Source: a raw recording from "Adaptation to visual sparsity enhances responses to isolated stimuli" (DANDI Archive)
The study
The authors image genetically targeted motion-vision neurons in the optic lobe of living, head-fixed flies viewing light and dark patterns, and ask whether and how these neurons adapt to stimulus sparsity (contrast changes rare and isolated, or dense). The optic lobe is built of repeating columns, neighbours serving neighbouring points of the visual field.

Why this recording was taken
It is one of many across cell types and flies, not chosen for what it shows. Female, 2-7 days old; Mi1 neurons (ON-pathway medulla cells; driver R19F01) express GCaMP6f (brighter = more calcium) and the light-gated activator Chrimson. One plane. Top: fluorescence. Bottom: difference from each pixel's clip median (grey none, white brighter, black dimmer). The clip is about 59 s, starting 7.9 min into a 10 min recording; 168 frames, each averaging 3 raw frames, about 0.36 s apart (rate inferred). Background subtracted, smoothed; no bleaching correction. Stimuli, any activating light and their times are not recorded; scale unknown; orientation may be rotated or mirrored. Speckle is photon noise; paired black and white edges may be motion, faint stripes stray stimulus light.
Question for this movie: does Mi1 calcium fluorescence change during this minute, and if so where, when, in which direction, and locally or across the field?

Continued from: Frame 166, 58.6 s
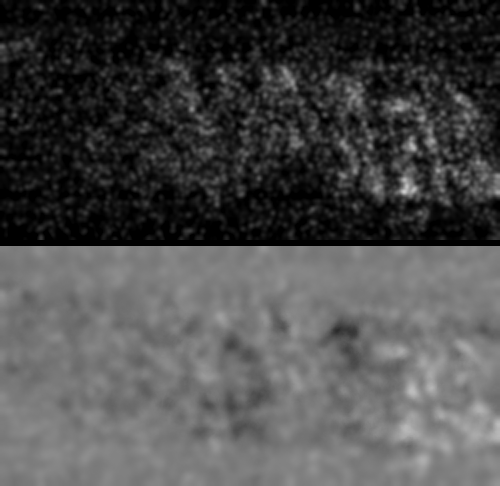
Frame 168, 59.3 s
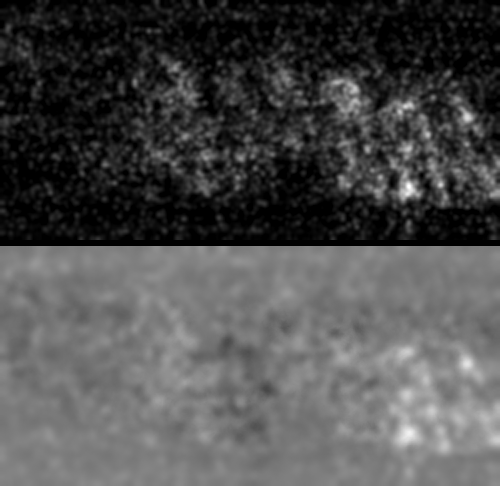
The far-flank Mi1 cells keep gaining calcium as the clip ends, and the arched column's suppression lifts late. In the adjoining flank column, sites through the column rise together, the one at the fibre margin most strongly by 59.3 s with a faint fibre leaving it, probably its axon. An upper arbor one column farther out brightens at 58.9 s and stays high. Sites along a column rising in place support one depolarized Mi1 cell per column, perhaps driven by lasting local brightening.

The arch remains clearly below its median at 58.9 s, then returns to about it within one step; the upper arbor beside it eases only slightly. Inhibition may have lifted in the arched column. The flank stays high as the arch recovers, so simple mutual antagonism fits poorly. The mid-band compact site is back at its median, while the column between it and the compact site beside the arch remains low. Sharper structure at 59.3 s suggests that refocusing contributes, but the flank's rise began at 58.2 s. The clip ends with Mi1 calcium still differing column by column.

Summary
Mi1 cells repeat about once per medulla column. In other work, each inverts L1's glutamatergic signal, with GABAergic help (PMC6845231), depolarizes to local brightening and excites T4; GCaMP6f reports the resulting calcium. Here two patterns overlap. One is slow and shared by mid-band, far and far-flank columns: raised until 12.8 s, falling to a minimum near 27 s, climbing to a nearly band-wide peak at 43.3 s, then declining until about 57 s. The other belongs to the arched column and its neighbours. The arched column, the narrow strip of the early notes, dims at about 5.0, 8.5 and 9.9 s while its surroundings are raised. Activity then passes from the compact site beside the arch, at 13.5 s, to the arch, raised from about 15 to 22 s while its flank falls. The arch lags through brief shared dips at 30.9, 34.8 and 40.5 s. After the 43.3 s peak it and its neighbour stay high until about 47.6 s, and it is raised again at about 54-55 s. By 59.3 s the far flank is active. Local brightening and inhibition could produce this, but stimuli are unrecorded.

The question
Yes. Mi1 fluorescence changes in both directions, locally and across the field. Shared change is the largest part: many columns fall together after 12.8 s, reach a minimum near 27 s, rise to 43.3 s and fall again. Clear local increases are the compact site at 13.5 s, the arch at 18 s, two neighbouring columns at 44-47.6 s and the far flank at 59.3 s. Clear local decreases are the arched strip at 5.0 s and the arched column at 40.5 s, when a shared dip adds to it. Sideways movement is too small to explain these, and structures keep their shape and place, but without a calcium-independent reference focus drift may contribute to shared changes. The movie cannot identify the cause or demonstrate adaptation.

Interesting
1. A similar sequence occurs twice, about 30 s apart: a band-wide rise peaks at 12.8 and 43.3 s, most columns then lose calcium, and the arched column and its neighbours stay active for several seconds. A repeating stimulus could do this. Confidence is moderate for the resemblance and low for a repeat, with only two cycles and different details. Stimulus times and more cycles would test it.

2. Raised calcium lasts several seconds in the arched column (about 15-22 s) and in two columns (43.3-47.6 s), longer than typical GCaMP6f decay. In other work Mi1 calcium holds a plateau during prolonged light (PMC13211874), so drive probably continues or repeats. Confidence is moderate. Timed brief and sustained flashes, with voltage imaging, would separate drive from slow calcium clearance.

3. Neighbours sometimes oppose each other: the flank is high while the arch is low at 5.0 and 58.9 s, and low from 18.5 s while the arch is active. Yet the flank's deficit deepens after the arch quiets and is shared with mid-band columns, so a shared stimulus pattern is as plausible as antagonism. Confidence is high for the opposition, low for the cause. Single-column stimuli, with and without blocking glutamatergic or GABAergic inhibition, would test it.

